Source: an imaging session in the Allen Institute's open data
# When the mouse pauses, the VIP cells of two visual areas part ways

VIP interneurons are often described as the cells that tell visual cortex the animal is up and running. In this mouse, that description fitted one visual area better than its neighbour. When the animal paused on its wheel, VIP cells in the lateromedial area (LM) went quiet, as expected. VIP cells in the primary visual cortex (V1), recorded at the same moment, stayed active and often burst together, chiefly while the eye was turned aside. When the mouse stopped to drink, with its eye centred, both groups quietened.

The two groups also burst at different times, weighted visual events differently, and in LM changed their behaviour over a few hundred micrometres. These VIP cells acted as local groups rather than as one signal of the animal's state.

## The cells and the experiment

VIP cells are inhibitory neurons named for the vasoactive intestinal peptide they make. Other work shows that they mainly inhibit somatostatin interneurons, which in turn inhibit pyramidal cells. An active VIP cell therefore tends to release nearby excitatory cells from inhibition. Somatostatin cells inhibit VIP cells in return, and in V1 the VIP cells favour faint stimuli and are suppressed by strong ones (Millman and colleagues, eLife, 2020). Running usually excites them, even in darkness (Pakan and colleagues, eLife, 2016).

This Allen Institute session followed 83 VIP cells in a four-month-old male mouse for 75 minutes, using two-photon imaging of the calcium indicator GCaMP6f. Thirty-two lay in V1, at depths of 75 and 225 µm. Fifty-one lay in LM, a higher visual area bordering V1, at 75, 150, 225 and 300 µm. Each field was about 400 µm wide and was sampled about 11 times a second. About 13 in V1 and 23 in LM were clear cell bodies; the dimmer "cells" may include dendrites and axons. Activity is given in SD, the standard deviation of each cell's own signal during the task.

For an hour, a photograph flashed for a quarter of a second every three quarters of a second, with grey in between. The mouse earned water by licking when the photograph changed. There were 266 changes, five of them rewarded automatically, and 169 flashes were omitted without warning. The eight photographs were nearly new to the mouse, which had seen them in only one earlier session. Five minutes of grey screen came before and after the task, followed by ten showings of a 30-second film.

The mouse ran for 82% of the task, typically at about 30 cm/s. It reported only 8 of 49 changes in the first nine minutes, then 86 of 114 over the next 34 minutes, and finally 1 of 98 in the last 17 minutes.

## A pause lowers LM activity but not V1 activity

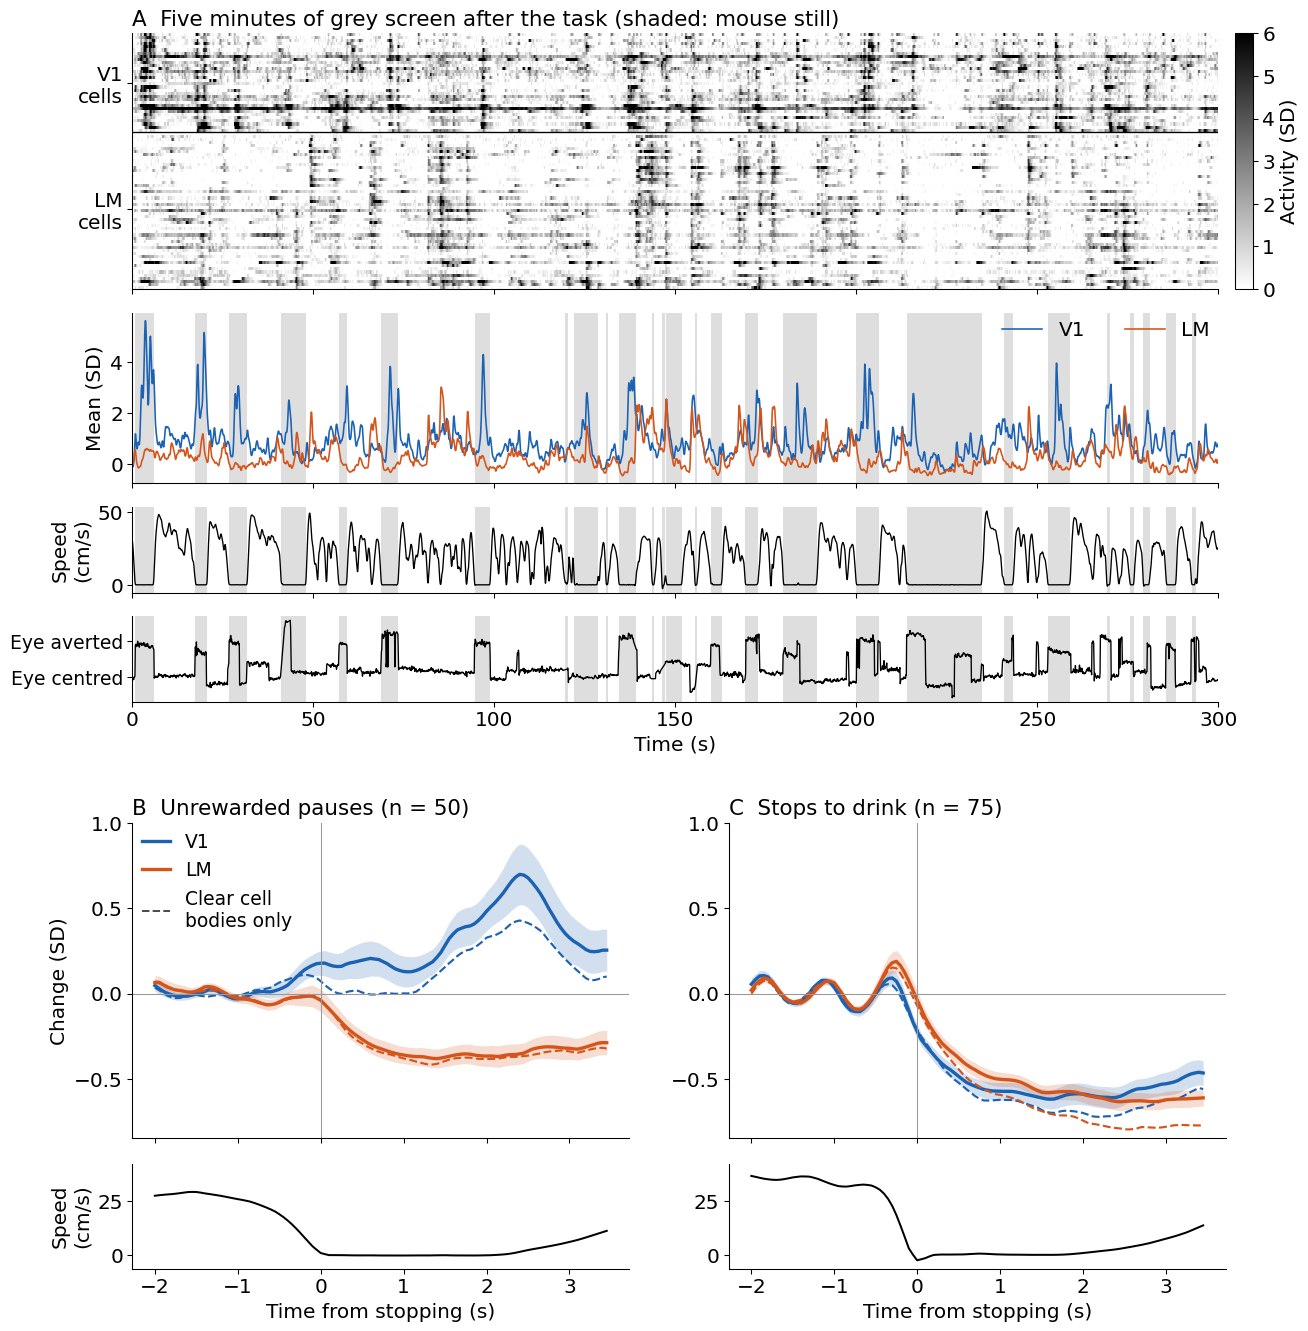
The mouse made 50 unrewarded pauses of at least two seconds during the task and the grey periods, 44 of them after it had given up working. One to two seconds into a pause, LM cells had fallen by 0.35 SD and V1 cells had risen by 0.33 SD (panel B; bands show standard errors). Forty-six of the 51 LM cells went down, and 26 of the 32 V1 cells went up. V1 changed more positively than LM in 46 of the 50 pauses. The split held at every depth, both with flashing images and on a blank screen.

The V1 rise was less dependable than the LM fall. It appeared in two thirds of pauses and measured only 0.18 SD in clear cell bodies. Among flashing images it was slight unless an omission fell within the pause.

Much of the rise came as group bursts (panel A), typically two to three seconds after the wheel stopped. On the grey screen after the task the mouse was still for 38% of the time, but 19 of the 26 V1 bursts fell in that time. Only 3 of the 18 LM bursts did.

General arousal is a poor explanation, because the pupil narrowed by about 8% during pauses. The V1 cells were not preparing the next run either, since their bursts came no closer to it than any other still moment. Movement of the brain is unlikely: the bursts brightened cells at both depths while the tissue shifted sideways by less than a micrometre on average.

The eye is a better suspect. In 41 of the pauses it shifted to one side; in the other nine, V1 barely changed while LM still fell. After the task, V1 activity averaged 1.39 SD when the mouse was still with its eye averted, 0.66 when it was still with its eye centred, and 0.73 when it ran. The bursts mostly came a second or more after the last eye movement, so they were not simple responses to a jump of the retinal image. Against this reading, stillness with an averted eye did not lift V1 above its running level before the task.

The LM cells behaved as though they had lost the excitation that accompanies running. The cause in V1 is a guess. The averted eye may have changed what that patch of cortex saw, perhaps moving the edge of the screen across it. Alternatively, somatostatin cells may have relaxed their hold on VIP cells faster than the running drive faded. In either case, running speed alone gave the wrong prediction for these cells.

## Stopping to drink quietens both areas

Stopping for water had a different effect (panel C). Over 75 rewarded stops, V1 cells fell by 0.60 SD and LM cells by 0.57 SD. Between 1.5 and 3 seconds after a correctly reported change, 75 of the 83 cells were reliably less active than before it, and one was more active. After missed changes, when the mouse usually kept running, the fall was under 0.1 SD.

This contrasts with a report that reward activates most VIP cells across the cortex during the early learning of an auditory task (Szadai and colleagues, eLife, 2022). The present mouse was well trained, and its reward was predictable. It also ran hard until the moment it licked, so a small reward signal could have been buried under the loss of running drive.

Drinking need not bring a suppression of its own. During the task, V1 cells sat 0.42 SD below their average while the mouse drank, with its eye centred. They sat almost as low, 0.37 below, when it stood without water and with its eye centred. Only with the eye averted did they stay near their average. Rewarded stops also came earlier in the session than most pauses and began from activity about 0.3 SD higher, leaving further to fall. Both areas probably lose their running drive at a stop, and something that accompanies the averted eye makes up the loss in V1.

## On the second day with these images, every V1 cell ramps through a gap

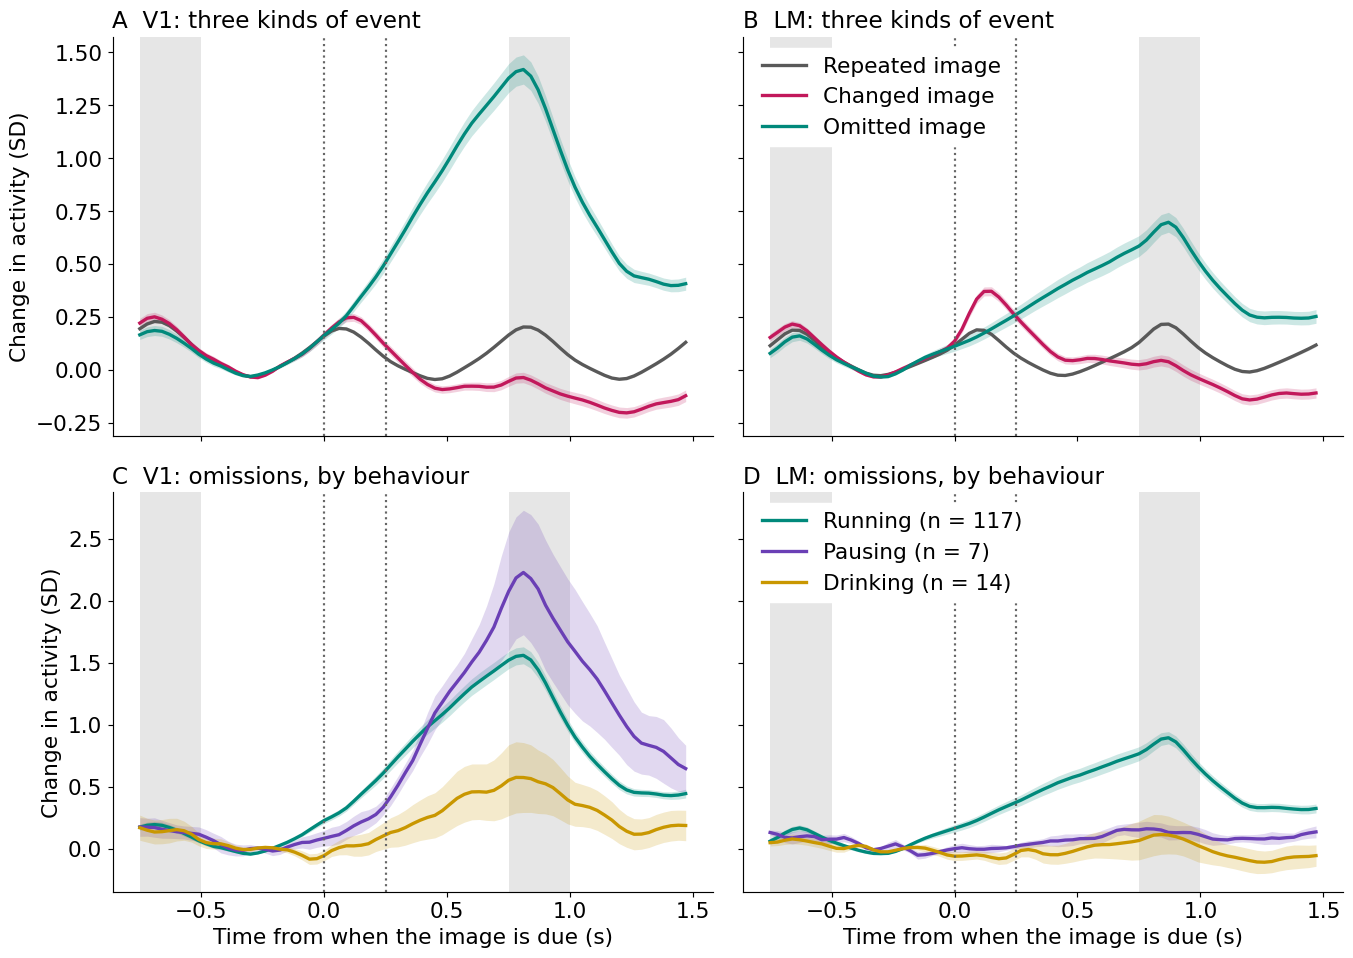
Earlier work with this task found two modes of VIP activity. Novel images drive the cells. Familiar images suppress them, and their activity instead climbs between flashes and through omissions (Garrett and colleagues, eLife, 2020). After only one previous session with these photographs, the V1 cells here were in the familiar mode.

In the figure, grey bars mark flashes and dotted lines mark the flash that was repeated, changed or omitted. All 32 V1 cells ramped during omissions, by a median of 0.99 SD more than around an ordinary flash. In LM, 42 of 51 cells did so, and the median over all LM cells was 0.43 SD. The V1 population rose beyond its ordinary range on 84% of single omissions, although a typical V1 cell did so on only 38%. The LM population did so on 46%.

The climb began about 0.3 seconds before the missing image was due, and it began at the same point before images that did arrive. An image cut it short, whereas an omission let it continue until the next flash. The cells therefore need not detect that anything is missing. Recovery from suppression by the previous image would be enough, although a learned expectation could give the same shape. Electrical recordings in this task likewise found that visual cortical firing ramps through omissions without a break (Science Advances, 2025, PMC12094227).

Strongly ramping cells reached half height mostly between 0.19 and 0.43 seconds after the image was due. Their order was moderately repeatable between separate sets of omissions (rank correlation 0.58), and neither area led.

The ramp also depended on behaviour (panels C and D). During running it averaged 1.19 SD in V1 and 0.59 in LM. During drinking it shrank to under 0.5 in V1 and almost nothing in LM. In the seven omissions that fell within pauses, mostly with the eye averted, V1 gave a full ramp of 1.40 SD while LM gave 0.14, against 0.37 during running in the same late period. Seven events are few, but they agree with the first finding. LM cells seem to need the drive of running before a gap can lift them, whereas V1 cells can ramp fully in some kinds of stillness.

The V1 ramp hardly depended on whether the mouse was working. During running it measured 1.12, 1.26 and 1.11 SD in the early, working and final periods. The LM ramp faded steadily, from 0.81 to 0.57 to 0.37. One guess is that LM cells were adapting over the hour. A general loss of signal seems unlikely, because their brightness changed by only about 5% and they were as active on the grey screen after the task as before it.

## Within LM, the ramp depends on where a cell sits

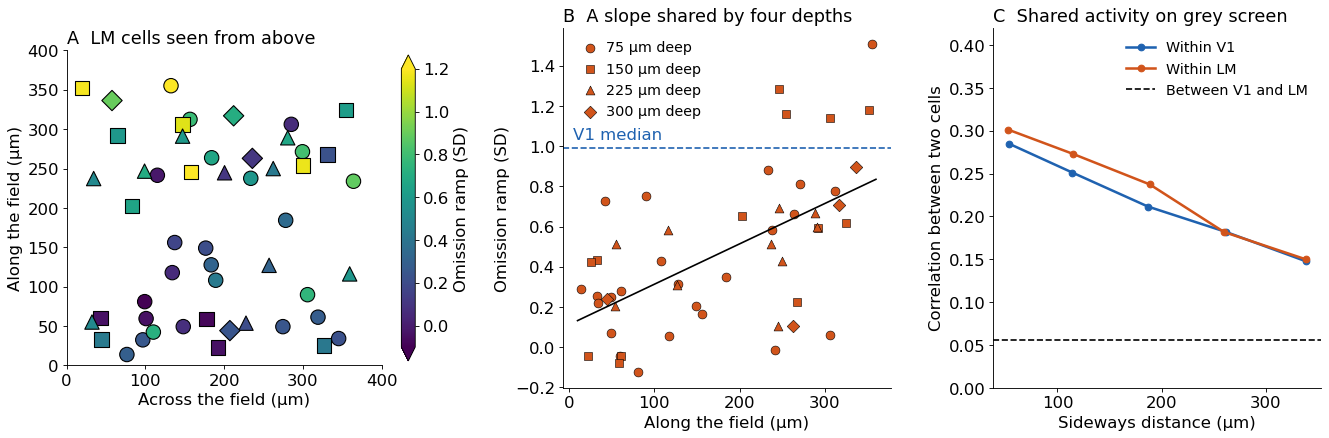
The weaker LM average hides a map (panels A and B). Cells in one half of the field had a median ramp of 0.25 SD, and cells in the other half 0.66 SD. Ramp size followed position along this axis with a rank correlation of 0.54, which shuffled positions matched less than once in a thousand times. The slope ran the same way at all four depths, in both halves of the session and after each of the eight photographs. The V1 field showed at most a weak slope, in the opposite direction.

The weak end was not simply unresponsive tissue. Its cells answered image changes at least as well as those at the strong end, at 0.16 against 0.13 SD. The slope also held among the brightest cells alone. The surrounding mesh of VIP axons and dendrites showed it even more clearly, with a correlation of 0.80, and the cells kept it when that background was fully subtracted. Depth mattered less than position.

The likeliest cause is the map of visual space. A few hundred micrometres of LM span a sizeable part of the visual field, so the two ends probably viewed different parts of the screen and received different mixtures of excitation and suppression. The field might also approach the border of another area. Receptive fields were not measured, so both ideas are guesses. The slope carries a wider caution: the strongest LM cells ramped as much as V1 cells, and some of the difference between "areas" may be a difference between two small patches.

## Spontaneous bursts stay close to home

During ten minutes of grey screen, the V1 cells burst together 33 times and the LM cells 32 times. A burst lasted just under a second at half height and raised the local average by about 1.8 SD. It detectably recruited a median of 34% of the cells in V1, or 46% in LM. In the other area only 4 to 6% of cells responded, close to the chance level. Just four V1 bursts fell within half a second of an LM burst.

Pairs of cells told the same story (panel C). Their correlation averaged 0.30 when they were less than 75 µm apart sideways, 0.15 beyond 300 µm, and about 0.06 between areas, which may simply reflect the greater distance. Vertical distance had a similar cost: nearby cells correlated at 0.33 at the same depth and 0.25 when separated by 150 µm of depth. The sideways decline held for pairs at different depths, which argues against shared stray light, and it survived allowance for running, pupil size, eye position and brain movement. The areas were not independent, however. Their average activities correlated at 0.24 on the grey screen and 0.61 during the task, with the flashes as a common input.

A single signal broadcast to all VIP cells cannot produce this pattern. Shared excitation from nearby pyramidal cells probably contributes, and mutual inhibition with somatostatin cells could turn a small local advantage into a burst. If so, VIP cells could lift inhibition from one patch of cortex for about a second while barely affecting the next area. Their targets were not recorded, so that consequence remains untested.

## LM cells mark a change, especially to one photograph

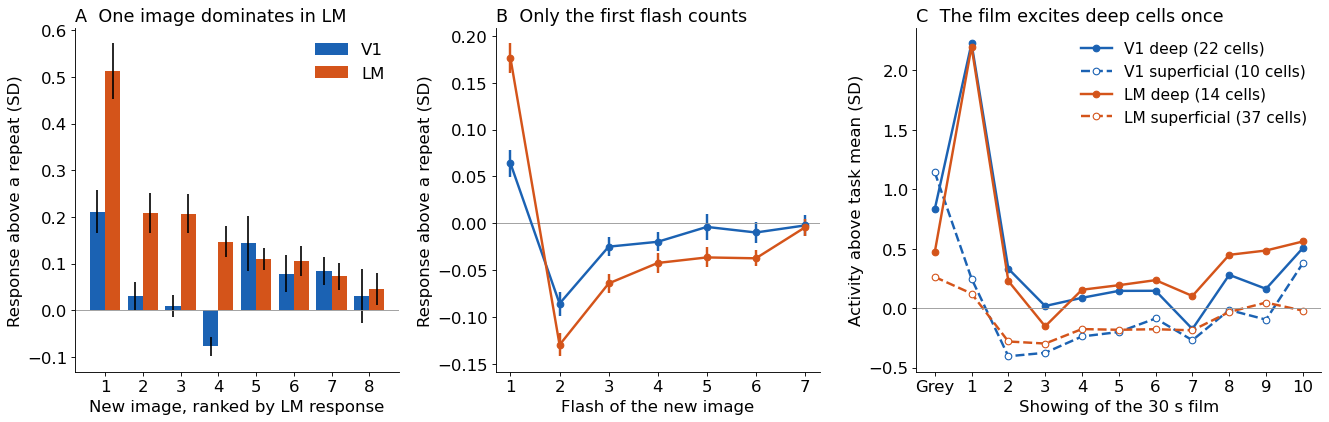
LM cells ramped less than V1 cells but responded more to a new image. Forty of the 51 responded reliably more to a change than to a repeat, compared with 15 of the 32 in V1. The extra response averaged 0.17 SD in LM and 0.06 in V1, and peaked within about 0.2 seconds. It is a small signal: when only discrete calcium events were counted, it remained detectable in 16 LM cells and 3 V1 cells. Ramping and change responses were not confined to separate cells, since 32 LM cells showed both.

The LM cells largely shared one preference (panel A). Of the 31 that distinguished among the photographs, 23 preferred the same one, although among clear cell bodies only about half did. It evoked 0.50 SD, against about 0.05 to 0.2 for the others. The extra response was gone by the second flash (panel B). The dip at that flash probably owes something to drinking and to calcium decaying from the first response.

This signal said little about the mouse's decision. It measured 0.19 SD on reported changes and 0.15 on missed ones, a gap that was unreliable once time, image and behavioural state were taken into account. Like the LM ramp, it faded over the hour, from 0.24 to 0.14 SD during running. The favoured photograph was reported 71% of the time in the working period while others reached 93%, and across all eight, response size did not predict detection.

The probable mechanism is that neighbouring VIP cells pool the output of the same excitatory cells, which adapt quickly to a repeated image. Pooling would explain the shared preference, and adaptation the loss of response after one flash.

## A film excites the deeper cells once

The first showing of the film raised V1 cells 1.70 SD above their task average, whereas the next nine showings averaged 0.11. In LM the values were 0.67 and −0.07. Part of this elevation was already present on the preceding grey screen, when V1 stood at 1.05 SD and LM at 0.30. Running speed and pupil size were within the range of the later showings.

Here the dividing line was depth rather than area (panel C). Cells at 225 µm or deeper, which made up most of the V1 sample but about a quarter of the LM sample, reached 2.2 SD in both areas. Twenty-one of these 36 cells rose more than 1 SD above their grey-screen level, against 1 of the 47 superficial cells, which on average fell. Clear cell bodies showed the same split. By the second showing the deep cells had dropped to 0.3 SD.

The same frames thus had very different effects half a minute apart. This happened only once, and it could reflect either the freshness of the film that day or the abrupt end of five blank minutes. One guess is that deeper VIP cells receive stronger visual excitation, which adapts with repetition, while superficial ones mainly feel the accompanying inhibition.

## What this session adds

Ramping through omissions and excitation during running are established properties of VIP cells. This one mouse shows how unevenly they can be distributed. A patch of V1 ramped whether the animal ran or paused, and burst during pauses, mostly with the eye averted. A patch of LM depended on running, marked image changes, and varied in its ramp more than twofold from one half to the other. A film divided both patches by depth. The simplest reading is that signals about the animal's state reach VIP cells widely, while local input decides when each group fires. Whether the two patches differ because of their cortical area or the part of the visual field each serves cannot be settled from one field in each.

